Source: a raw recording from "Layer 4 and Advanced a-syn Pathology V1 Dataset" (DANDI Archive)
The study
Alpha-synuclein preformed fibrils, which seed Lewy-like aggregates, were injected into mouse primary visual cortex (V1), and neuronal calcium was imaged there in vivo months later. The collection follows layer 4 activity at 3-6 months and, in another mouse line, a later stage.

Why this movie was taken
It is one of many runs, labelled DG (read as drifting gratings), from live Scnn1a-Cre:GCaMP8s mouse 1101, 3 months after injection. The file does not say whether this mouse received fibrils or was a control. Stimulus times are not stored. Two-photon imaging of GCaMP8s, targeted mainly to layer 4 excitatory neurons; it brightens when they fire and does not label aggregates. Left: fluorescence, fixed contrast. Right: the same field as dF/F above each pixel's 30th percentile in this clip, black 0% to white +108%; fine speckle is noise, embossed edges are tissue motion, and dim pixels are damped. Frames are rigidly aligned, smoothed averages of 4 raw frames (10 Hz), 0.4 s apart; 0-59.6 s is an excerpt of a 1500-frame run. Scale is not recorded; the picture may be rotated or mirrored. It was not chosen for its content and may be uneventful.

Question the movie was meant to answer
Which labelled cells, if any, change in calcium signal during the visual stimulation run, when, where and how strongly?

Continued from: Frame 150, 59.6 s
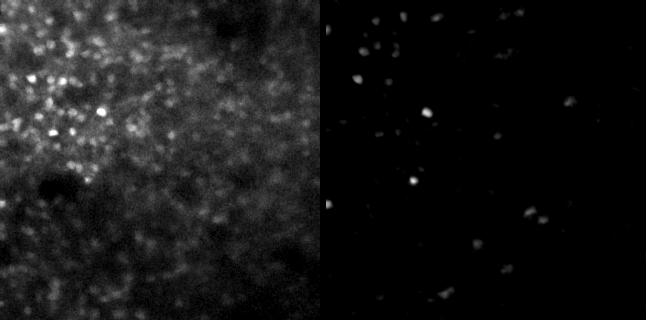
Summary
Layer 4 excitatory neurons receive visual thalamic input and pass it into cortical circuits. Their spikes admit calcium, which brightens GCaMP8s until it is cleared. Throughout this movie, sparse, changing subsets of these neurons were active while most labelled cells stayed near baseline. A few cells were raised at 0 s, and activity then moved between the dense patch and the tissue beyond the presumed vessel, where a cluster switched on at 11.6-12.8 s. After a quieter spell, several patch neurons rose together by 27.6 s, and some stayed active or recovered through 38 s; one remained raised until about 47 s. New sets followed at 40.0, 42.8-44.0, 45.2 and 47.6 s, the last including four cells from the 12 s cluster. One patch neuron held very high calcium from 48.4 s until it weakened from 53.6 s. A vessel-side neuron was bright from 55.2 s to the end, joined at 58.8 s by two strong patch neurons. Diffuse signal repeatedly rose and collapsed, by roughly 15-25% around its baseline and in similar proportion across bright and dim tissue, probably through neuropil, focus or light-level changes.

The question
The movie answers this partly. It shows clearly that some cells change, where and when. The strongest were compact patch somata at 8.8-11.6, 27.6-28.4, 29.6-36.8, 40.0-41.2, 42.8-47.6, 48.4-52.8 and 58.8-59.6 s, with a vessel-side cell at 5.2-5.6 s and again from 55.2 s, and a field-edge cell at 8.0 s. The brightest approached or reached the display limit of +108%, so their true peaks are unknown; most others rose more modestly. Compact signals that outlasted background collapses (28.4, 41.2, 50.8 and 59.2 s) are the best evidence for firing. Responses in dim tissue are probably underestimated. Without stimulus times, the movie cannot show which changes the gratings caused or any tuning. A spontaneous run from the same mouse a month later looks similar, with about 9% of its active cells raised at a time against 7% here, so sparse, rotating activity is not in itself a sign of visual drive. Without treatment identity, the movie says nothing about alpha-synuclein.

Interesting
1. Four neurons beyond the vessel that rose together at 12.0-12.8 s did so again at 47.6-48.8 s, and at no time between. Two separated patch neurons strong together at 27.6 s likewise rose together at 58.8 s, without all their earlier partners. Each set may share tuning or belong to one assembly. I am fairly sure of their identity but unsure of the link, since two coincidences could be chance and the background brightened both times. Pairwise correlations across the full run, aligned to stimulus times, would test it.

2. Some neurons held raised calcium for many seconds, one patch cell for about 20 s (27.6-47.2 s) and another for about 14 s (27.2-41.2 s), while others faded within about a second. GCaMP8s signals fell by half in a median of 0.14 s after a grating ended in mouse V1 (PMC10060165), so the sensor's own decay cannot explain such durations. Sustained drive, hyperexcitability or slow calcium clearance could. The durations are clear; their cause is not. Stimulus alignment, spike inference and targeted recording would help, followed by comparing known fibril and control mice.

3. Several somata with bright resting fluorescence barely rose at 59.6 s. They may have high sensor expression or raised resting calcium, or continuous firing may have lifted their baseline. One such cell did rise at 27.6 s, so brightness does not mean unresponsive. I am confident only of the mismatch. Lifetime or ratiometric calcium measurements and later aggregate staining of the same cells could separate these.

